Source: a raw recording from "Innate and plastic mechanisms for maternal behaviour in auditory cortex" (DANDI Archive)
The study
Mouse pups away from the nest emit ultrasonic distress calls, and virgin females can learn to retrieve them while co-housed with a mother and litter. The authors imaged calcium in excitatory or inhibitory neurons of the auditory cortex of female mice while playing pure tones, recorded pup calls, or calls morphed in tempo.

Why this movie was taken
It is one of many recordings collected to compare sound responses across females with different pup experience. This is mouse EV84 (C57BL/6), a pup-experienced, co-housed virgin; right auditory cortex in vivo, two-photon imaging of excitatory neurons. The indicator is not named; a cell brightens as calcium rises with firing. Pup calls with changed intervals between syllables were played (the session label includes '61f', listed among the prototype calls), but sound times are not stored, so no change can be tied to a sound. One grey panel, 232 frames about 0.26 s apart, 0 to 59.14 s, cut from raw frames 152-385 of 820. A running mean of 3 frames (0.8 s) and slight smoothing blur fast changes. Fixed contrast, gamma 0.7; no motion or bleaching correction. Scale not recorded; the picture may be rotated or mirrored. The excerpt was not chosen for its content and may be uneventful.

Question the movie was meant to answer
Which excitatory neurons, if any, change in brightness during playback of tempo-morphed pup calls, when, and how similarly to one another?

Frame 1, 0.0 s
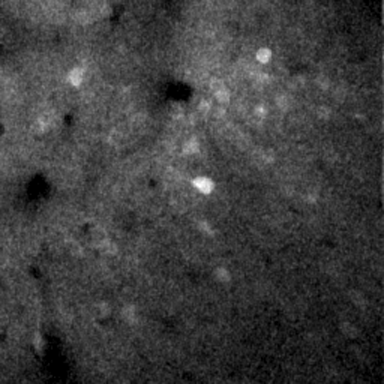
These are excitatory neurons in the auditory cortex of a living female who has lived with a mother and litter. When such a neuron fires, voltage-gated channels let calcium into its soma; calcium enters within milliseconds but is cleared over hundreds of milliseconds or longer, so the indicator reports bursts better than single spikes. Cortical excitatory cells usually fire sparsely, held in check by local inhibition, and in other work pup experience changes how auditory cortex responds to calls. Playing calls with altered gaps between syllables probes whether these cells care about the rhythm of the call.

At the start, most of the population appears to be at low calcium: faint somata barely rise above a diffuse haze of labelled dendrites and axons, the neuropil. Blood vessels, which hold no indicator, probably make the dark gaps. Three somata stand out: a very bright one tapering to one side, probably toward a dendrite, a compact round one, and a dimmer one beyond the nearest large vessel. The round cell looks filled throughout, with no dark nucleus, which can mean heavy indicator expression or poor health. One frame cannot separate high resting brightness from firing; only later rises and decays can.

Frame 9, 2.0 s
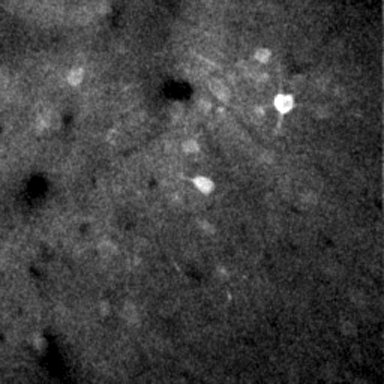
One excitatory neuron has probably just fired a strong burst. A faint soma near the compact round cell stays at its low level until 1.3 s, is bright by 1.8 s and is the brightest cell in view by 2.0 s. Such a fast, large rise fits spikes opening voltage-gated calcium channels faster than pumps and exchangers can clear the ion. One process lights up clearly with the soma and others faintly, as expected if spikes spread back into the dendrites. Part of its soma is slightly dimmer, consistent with indicator kept out of the nucleus.

Its neighbours do not join in, so this looks like sparse firing rather than a shared wave; whether a call drove it is unknown. The round cell instead dims, losing about a quarter of its excess brightness between 0.5 and 2.0 s. Part of what I saw at the start was therefore probably calcium left from earlier firing, rather than heavy expression or poor health alone. The tapered cell stays bright without a clear transient, favouring high resting brightness. Thin processes elsewhere sharpen; a slight focus shift could explain those, but hardly the burst.

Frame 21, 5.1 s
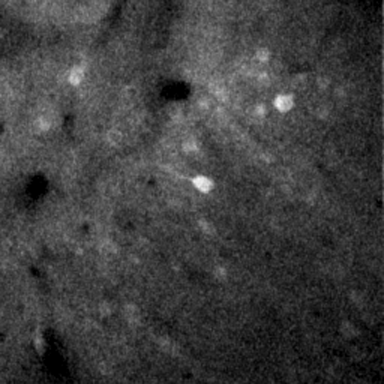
The neuron that burst is now clearing its calcium. Its soma stays near peak until about 2.6 s, then dims steadily, losing half its rise by about 5.3 s, with no second burst. Pumps and exchangers probably remove the ion, while slow release of calcium from the indicator, and perhaps a few trailing spikes, stretch the decay over seconds. Its main process fades from view by about 4.6 s, before the soma. A thin dendrite has more membrane per volume and clears calcium faster, but it also starts dimmer and is lost in the neuropil sooner.

The compact round neuron keeps dimming alongside it, by now to less than half of its early brightness, so it too is probably recovering from firing that began before the clip.

Near the lower vessel, a spindle-shaped swelling with a thin process at each end brightens from about 3.6 s, peaks near 4.4 s and is fading at 5.1 s. It could be an elongated soma with its dendrites giving a weak calcium response. The tapered soma dims briefly near 4.8 s as its process becomes traceable farther, so slight tissue movement may contribute.

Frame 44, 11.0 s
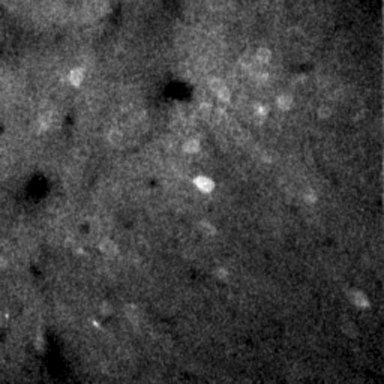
A second excitatory neuron has probably begun to fire as the first finishes recovering. At the edge of the population, far from the first, a barely visible soma stays faint through 10.5 s and is clearly brighter by 11.0 s. That jump exceeds the sharpening of other somata, so focus alone is an unlikely cause. The two cells rise about 9 s apart, which argues against a shared event but cannot show whether they prefer different calls.

The first neuron dims most between 5.1 and about 8 s, then levels off as a faint ring slightly above its starting level. Its calcium was cleared without another visible burst. The compact round neuron also reaches a low, steady level by about 8 s, completing the decline it began at 0.5 s.

Near the lower vessel, a tiny process lights up from 8.0 s, peaks near 9.7 s and is fading at 11.0 s. The tissue moves briefly near 8 and 10 s, but the process stays bright in the sharp frames between, so local calcium in a dendrite or axon is likelier than focus. A small neuron beside the first, faint at 0.0 s apart from a bright core, brightens slightly at 11.0 s, too briefly to call firing.

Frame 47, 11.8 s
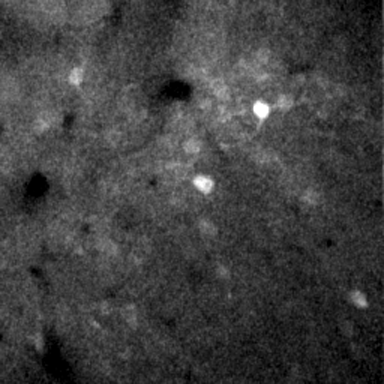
The small-cored neuron beside the first has probably fired a strong burst. From a bright centre at 11.0 s, its whole soma brightens through 11.3 and 11.5 s to become the brightest in view at 11.8 s. A process leaving it appears from 11.5 s, with a thinner branch toward the nearest large vessel. This fits calcium entering through voltage-gated channels as spikes spread into dendrites. The averaging over frames stretches the onset, so the true rise may be faster. The brightening I discounted at 11.0 s now looks like the start of this burst. The cell is distinct from the compact round neuron, which stays dim and takes no part.

Nearby somata change little, so a focus shift may help reveal the processes but cannot readily explain the soma's jump. The edge neuron peaks at about 11.5 s and is only just past it, so two distant cells overlap in activity, their rises beginning within a few tenths of a second of each other. Shared drive or coincidence are both possible. The tiny process near the lower vessel has nearly faded, and the tapered cell shows no rise.

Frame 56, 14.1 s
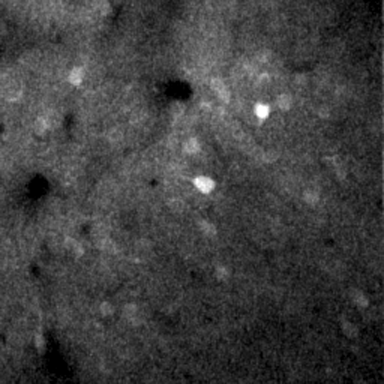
Both recently active neurons are now clearing calcium, at visibly different rates. The edge neuron has lost half its rise by 12.5 s, about 1 s after its peak, and by 14.1 s is only a little above the neuropil. The small-cored neuron stays very bright throughout, dimming only slightly by 14.1 s, although much of its soma is at the display's ceiling, which hides early decay. A larger spike burst, leaving more calcium to pump out, probably explains its slower recovery; trailing spikes or more indicator buffering the ion are alternatives.

At 12.3 s a long, thin process is traceable past the adjacent soma, apparently from the small-cored cell. It fades by 13.3 s and the shorter process shrinks to a stub, again before the soma, consistent with faster clearance in thin dendrites. Focus may contribute, because the tapered cell's process reappears and faint ring-shaped somata sharpen. One such ring beside the edge neuron becomes clearer as that neuron dims, so defocus alone is unlikely. No other soma shows a convincing burst.

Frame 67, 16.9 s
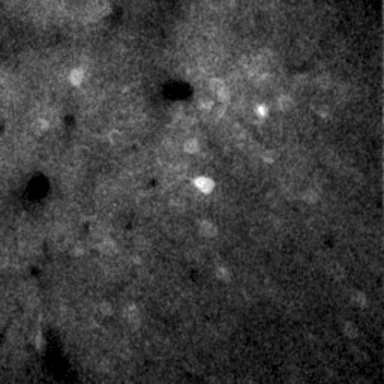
The small-cored neuron is now clearly clearing its calcium, with no sign of a second burst. Its soma shrinks from an evenly bright disc at 14.1 s to a small bright core inside a dimmer rim by 16.9 s, and the stub of its process fades. The core was already its brightest part at rest, so the cell is mainly returning to its own resting pattern, probably because more indicator fills its centre than its rim. The core remains near the display's ceiling, so its calcium is not yet cleared and the relative speed of core and rim cannot be judged. A slower drain of nuclear calcium, as known from other cells, is possible but not shown here.

The rest of the population stays quiet: the tapered soma holds steady while its process fades again, and a few faint somata become more ring-like, as the imaged plane drifts slightly. No new cell bursts, so activity remains brief and confined to a few neurons.

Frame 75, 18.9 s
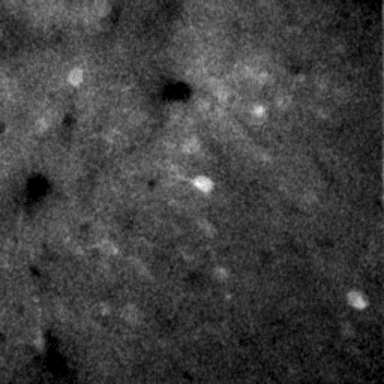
The edge neuron has probably fired again, about 8 s after its first response. Its soma stays near the neuropil level through 18.2 s, is bright by 18.7 s and brighter still at 18.9 s, as spikes bring calcium in faster than it can be removed. I take this as the same cell, although a faint neighbour lies close by. That neighbour blurs while this soma brightens, so a focus shift alone is an unlikely cause.

The small-cored neuron does not join this time: its core keeps dimming inside a faint rim. The earlier overlap of these two cells was therefore not repeated, which weakens the case for tightly shared drive, though one repeat cannot settle it. A recurring call is one possible trigger for the edge neuron, and spontaneous firing another.

The tapered cell's process reappears by 18.7 s without any rise in its soma, again pointing to slight tissue movement through focus.

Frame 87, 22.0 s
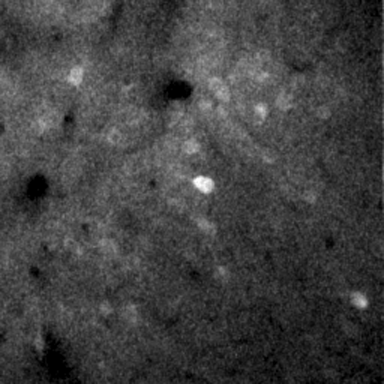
The edge neuron's second response proves stronger and longer than its first, and the cell is now slowly clearing the calcium. Its soma peaks near 19.5 s at about twice the height of its first response. It loses half that rise by about 21 s, compared with 1 s after the first peak, and at 22.0 s still stands well above the neuropil. More spikes, or a longer train, probably left more calcium for pumps and exchangers to remove. Because one cell shows both time courses, fixed differences in indicator level between cells are not needed to explain a slow recovery. The whole tissue moves briefly near 19.4 s, but this dims the tapered soma, so it cannot account for the rise.

The small-cored neuron does not join: its core flickers with the movement and dims by 22.0 s, without a new burst. An elongated soma just below the tapered cell brightens modestly from about 19.5 s, with curved thin processes visible beside it until about 20.2 s. The movement could have revealed both, so I do not count it as firing. The edge neuron's response remains the only convincing one.

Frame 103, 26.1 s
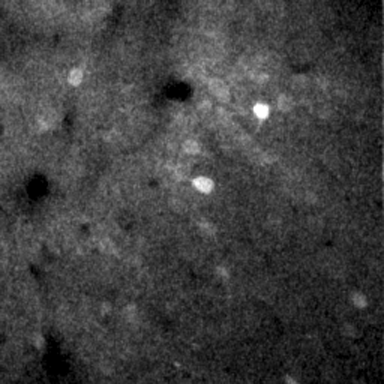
The small-cored neuron has probably fired a second strong burst, nearly 15 s after its first. A small brightening of its core around 24 s, in a steady field, may be a few spikes. From 25.6 s it then rises steeply, and by 26.1 s the whole soma is uniformly bright, probably at the display's ceiling, with a short process leaving it lit. This repeats the earlier pattern, as expected if spikes again open calcium channels in the soma and nearby dendrite. The adjacent faint somata hardly change, so a focus shift cannot explain the jump.

A structure cut off by the field boundary, perhaps another soma, brightens from about 25 s and peaks near 25.9 s, slightly ahead of this burst. Shared drive or coincidence could explain that timing. Meanwhile the edge neuron is still clearing calcium, with no new rise. It and the small-cored neuron have now each burst without the other, further weakening the case for tightly shared drive. Between its bursts the small core stayed only modestly above its level at 0.0 s, so most of it was probably resting signal.

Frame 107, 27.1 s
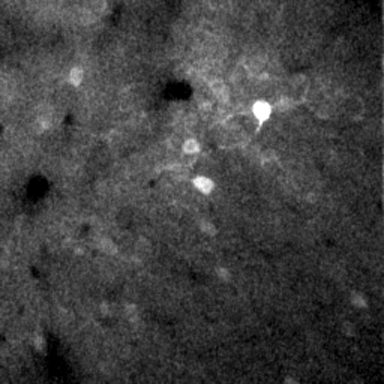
The small-cored neuron is still building up calcium, and its burst now reaches several of its processes. Its soma is probably at the display's ceiling, so its apparent growth through about 26.6 s is better read as the dimmer rim filling with signal than as swelling. The process seen at 26.1 s becomes a bright, tapering stalk. A thin branch on the side toward the nearest large vessel appears at 26.4 s, and another past the adjacent soma by 26.6-26.9 s. Several of these lie where thin processes lit at 11.5-12.0 s, which supports spikes invading the same dendrites and opening calcium channels there. None has clearly faded by 27.1 s, so firing may be continuing, though frame averaging prolongs the signal.

The ring-shaped neighbour of the tapered cell probably fires too, more weakly. Its soma brightens from 26.4 to 27.1 s, about 1 s after the larger burst began, with a curved process beside it. No matching change occurs in the tapered soma or in other rings, so focus alone is unlikely. It did not rise during the first burst, so the two cells are not tightly linked. The edge neuron shows no new rise.

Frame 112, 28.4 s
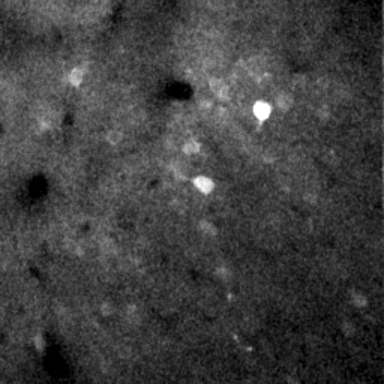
The small-cored neuron has probably passed the strongest part of its burst and begun clearing calcium, first visible in its processes. The thin branch toward the nearest large vessel is lost by 27.6 s, and the bright stalk weakens from 27.9 s to a short stub at 28.4 s. The soma still looks saturated, so any early decline there is hidden. Thin dendrites losing signal before the soma repeats the first burst and fits their faster clearance.

The ring-shaped neighbour of the tapered cell peaks at 27.1 s, loses half its rise within about half a second and is only a little above its starting level by 28.4 s, as its curved process vanishes. That is how a few spikes' worth of calcium would look; a small focus change may have shortened it, because the tapered cell's process reappears by 27.9 s while its soma holds steady.

Far from these cells, three bright specks stand out by 27.9 s, roughly in a line. The farther two rise and fade together, so they may be swellings of one axon or points on one dendrite, while the third had also flickered earlier. The edge neuron shows no new rise.

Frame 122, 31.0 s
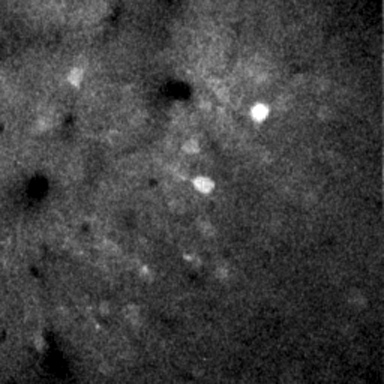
The small-cored neuron is probably still clearing its second burst, slowly, with no sign of another. Much of its soma stays at the display's ceiling, so early decay is hidden. By 31.0 s the bright area is smaller and rounder with a soft rim, and the stub of its process is almost gone. As after the first burst, signal lingers longest in the core. Tissue movement contributes at 31.0 s, because the bright area shifts slightly, the edge neuron and its neighbour both blur, and the tapered cell's process extends while its soma holds steady.

The three specks proved brief: they fade by 28.9 s and are essentially lost by 29.7 s. Two other small spots then emerge below the tapered cell from about 29.7 s, level off near 30.2 s and brighten again at 31.0 s, with no clear soma response beside them. The first step precedes the movement and suggests local calcium in dendrites or axon swellings, but the second coincides with it. Both spots also brightened faintly during the movement near 19 s, so focus probably exaggerates them. No new soma convincingly fires.

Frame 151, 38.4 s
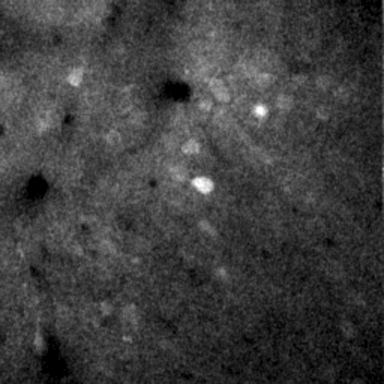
The small-cored neuron has cleared roughly half of its second burst, more slowly than its first. Its soma shrinks gradually from a large saturated disc at 31.0 s to a bright core with a dim rim by 38.4 s, nearly 13 s after the burst began; the first burst reached a similar brightness in about 5-6 s. A longer spike train, or spikes trailing on, probably explains this, though saturation hides when decay started. The core is still at the display's ceiling and well above its resting level, so much of its signal remains calcium rather than resting brightness.

The two spots below the tapered cell fade by 34.8 s. Near the lower vessel, the spindle-shaped swelling with a process at each end lights up again, in the same place and form as near 4 s. It rises from 32.8 s, peaks at 33.3 s and is half faded by about 34.3 s. The field is steady at its peak, so this is probably an elongated neuron giving a weak calcium response, its dendrites lit with its soma; a focus change remains possible. No other soma convincingly starts a burst.

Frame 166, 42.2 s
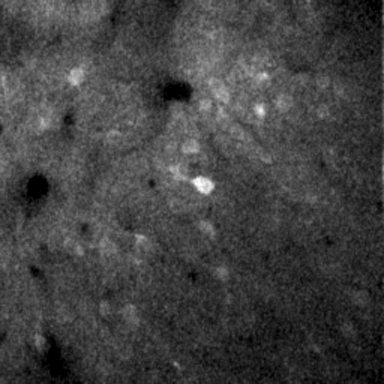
An excitatory neuron between the compact round cell and the small-cored cell has probably fired for the first time here. It is not the neuron that burst at 2 s, which lies to one side and stays dim. Its soma is barely above the neuropil at 38.4 s, brightens by 38.9 s, peaks near 39.4 s and loses half its rise within about 0.8 s, leaving a small residual signal at 42.2 s. The response is weaker and briefer than the 2 s burst, so fewer spikes probably let in less calcium. Signal concentrates in a cap on one side, perhaps cytoplasm beside an indicator-poor nucleus cut off-centre. Similar somata nearby do not brighten with it, so focus alone is unlikely.

The small-cored neuron does not join. Its core comes off the display's ceiling and dims further by 42.2 s, so what remained at 38.4 s was largely calcium still clearing.

Far away, beside a small vessel, two beads on a thin process brighten together, peak near 39.4 s and are nearly lost by 41.0 s. Their shared time course suggests calcium in one axon or dendrite, though movement through focus is possible. The tapered soma holds steady as its process reappears.

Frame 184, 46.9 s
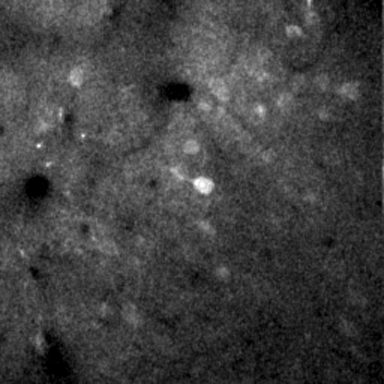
Two excitatory neurons at the far side of the population, beyond the compact round cell, have probably begun to respond together. Both somata are close to the neuropil level through 43.8 s. One is clearly bright by 45.3 s, with signal in a cap and a lit process nearby that may not be its own. The other rises more weakly and diffusely from about 44.5 s. Both persist at 46.9 s, as expected if spikes brought in calcium that is only slowly removed. The imaged plane also drifts slightly after about 43 s, so focus could contribute. Shared drive is possible, but the near-coincidence happens once here.

The neuron that fired near 39 s finishes clearing its calcium by about 44.5 s, and the small-cored neuron nears its starting level without a burst.

A short bright streak on a faint soma, a curved process beside the nearest vessel and a lone speck each light briefly near 43 s. Four specks then appear among distant neuropil from about 45 s and strengthen in step with one another. That shared time course suggests calcium in several swellings of one axon, or of axons active together; a change of focus is less likely to light scattered points so alike.

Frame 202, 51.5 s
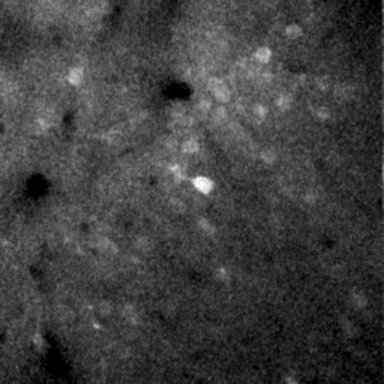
The compact round neuron, the one bright and dimming at the start, has probably fired again. Its soma is hard to separate from neuropil at 46.9 s, becomes a faint ring from about 49 s, and is clearly brighter and fuller by 51.5 s. Slight refocusing could reveal the ring, but neighbouring somata do not brighten to match at 51.5 s, so calcium entry with spikes is likelier for the last step.

The two far neurons now part ways. The diffuse one declines gradually from about 47 s, nearing neuropil by 51 s. The capped one dips at 47.6 s, while the tissue moves, then rises to nearly twice its first height at 48.6 s and dims steadily to about half by 51.5 s. Movement explains the dip but not so large a rise, so it probably fired a second time, and shared drive looks weaker.

The edge neuron rises modestly at 47.6 s and again at 49.7 s. The structure at the field boundary brightens just after that, near 50.2 s, so they may share input. The four distant specks fade together within about a second, partly during the movement, as brief axonal calcium might. The small-cored neuron stays quiet.

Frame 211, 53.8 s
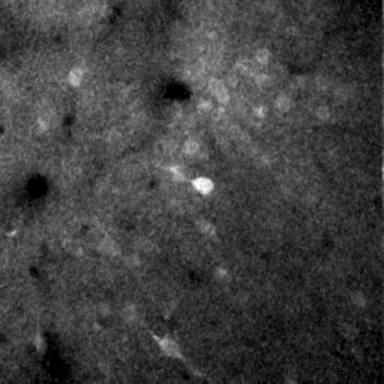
The elongated neuron near the lower vessel has probably fired its strongest burst yet. It is the spindle-shaped cell that lit weakly near 4 and 33 s. Its soma is near the neuropil through 53.0 s, a faint streak appears at 53.3 s, and by 53.8 s the soma and a process at each end are bright. Spikes opening calcium channels in the soma and nearby dendrites would explain this, and the opposed processes could be the apical and basal dendrites of a pyramidal cell. Nearby somata hardly change, so the rise is unlikely to be focus alone, although slow drift of the imaged plane may make the cell more visible than before.

The compact round neuron is already clearing calcium: it peaks near 51.7 s, loses half its rise by about 52.5 s and is a dim ring by 53.0-53.8 s. The capped far neuron fades into neuropil over the same period, continuing the smooth decline it began after 48.6 s. Their different starting times fit separate clearance better than a common change of focus. The tapered soma holds steady, and the small-cored neuron shows no new burst.

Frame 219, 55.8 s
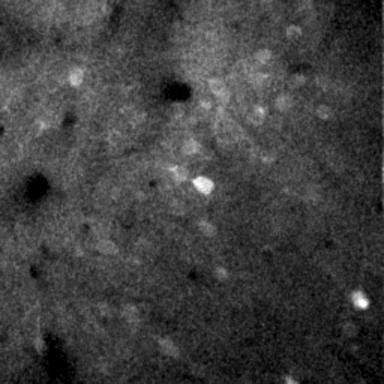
The edge neuron has fired strongly again, about 36 s after its large burst near 19 s. Its soma is barely visible at 54.0 s, rises through 54.5 and 54.8 s, and is near its brightest by 55.6 s, with a thin process faintly lit at 55.0-55.6 s, as expected if spikes drive calcium into soma and dendrite. Its ring-shaped neighbour stays faint, so focus alone cannot explain the rise.

The structure cut off by the field boundary, perhaps another soma, brightens from 54.0 s, slightly earlier, and peaks near 55.0 s. It also brightened close to the edge neuron's small rise near 50 s, but near 26 s it did so alone of the two. Shared drive on some occasions, or coincidence, could explain this.

The elongated neuron peaks near 54.0 s, then loses its processes by about 54.8 s and half its rise within about 1.3 s, becoming a dim oval by 55.6 s. That is similar to the edge neuron's first, modest response, so calcium clearance after fairly few spikes can explain it without invoking movement. The ring of the capped far neuron reappears at 55.8 s, too briefly to call a response.

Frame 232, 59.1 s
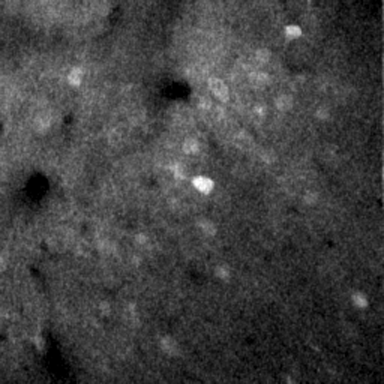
The capped far neuron, which responded at 45 and 48 s, has probably fired again. Its ring brightens from 55.8 s to a small peak near 56.6 s, softens by 57.3 s, then rises sharply by 58.1 s and stays bright at 59.1 s, its highest level yet. Its signal fills a cap, probably cytoplasm beside an indicator-poor nucleus. Neighbouring somata do not brighten to match, so spikes bringing in calcium are likelier than focus alone.

The edge neuron clears its calcium steadily, losing half its rise by about 58 s, yet remains above the neuropil at the end, consistent with slow removal after a strong burst. The structure at the field boundary fades too, so shared drive remains possible but unproven.

The elongated neuron brightens a second time, with its processes, peaking near 57.6 s at less than its 54 s height, then softens to an oval. The tapered cell's process shows no matching surge, so a further weak response is likelier than movement alone. The compact round and small-cored neurons stay quiet, and activity ends as it began: sparse, and untied to any call.

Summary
Excitatory auditory cortex neurons admit calcium when they spike and clear it over seconds, so brightening reports recent bursts. Here activity was sparse and staggered. The compact round neuron was already clearing calcium at the start and fired again near 51.5 s. A neighbour burst at 2 s. The small-cored neuron fired at 11-12 s and again at 26 s, lighting many of the same dendrites, and cleared more slowly the second time. The edge neuron rose near 11, 19 and 55 s, with small rises at 47.6 and 49.7 s. The ring-shaped neighbour of the tapered cell responded briefly at 27 s and another soma near 39 s. An elongated neuron near the lower vessel lit near 4, 33, 54 and 57.5 s, and the capped far neuron at 45, 48.5 and 58 s. The tapered soma stayed bright throughout.

Few cells were active at once. That fits awake rat auditory cortex, where sounds strongly drive fewer than 5% of neurons at any instant (PMC2214813), although whether sounds drove these bursts is unknown. The tissue moved briefly near 8, 10, 19.4, 31.3, 34.7 and 47-48.5 s and the imaged plane drifted slowly, which weakens some modest events but not the large bursts.

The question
Partly answered. About ten somata clearly or probably change. Their responses differ in timing, size and decay. Weak ones lose half their rise in about 0.5-1.3 s, most larger ones in about 1.5-3 s, and the small-cored neuron's two bursts in roughly 4 and 10 s, measured from a saturated peak. One cell can do both: the edge neuron took 1.0, 1.5 and 2.6 s after its three main rises. The edge and small-cored neurons overlapped at 11-12 s, then each burst without the other. The structure at the field boundary rose near the edge neuron at 50 and 55 s, but without it at 26 s. No population-wide response appeared. Because sound times are not stored, the movie cannot show whether calls, their tempo or spontaneous firing caused any burst.

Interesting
1. The small-cored neuron stayed bright far longer after its second burst, with the soma saturated for several seconds. A longer spike train is likely; slower calcium removal is possible. Moderately sure, given saturation. Simultaneous cell-attached recording at lower gain would separate these.

2. The tapered soma stays bright without a transient here, and also in two other recordings of the same field, in which several of its neighbours do respond. Heavy indicator expression, poor calcium control or steady firing could explain it; in other work, GCaMP-filled nuclei go with weaker responses (PMC9699699), but the indicator here is not named. The steadiness is clear, the cause unknown. A co-expressed calcium-insensitive marker, a focal stack checking nuclear filling, and targeted recording would distinguish them.

3. Small processes light without an obvious soma response beside them: one near the lower vessel around 9-10 s, two beads at 39 and again at 47 s, and four scattered specks at 45-47 s that rise and fall in step. They could be axons or dendrites of out-of-plane cells, carrying input into this patch. The shared time courses make local calcium moderately likely, but their source is unknown. Fast volumetric imaging with a reference marker, or an axon-targeted indicator, would test it.

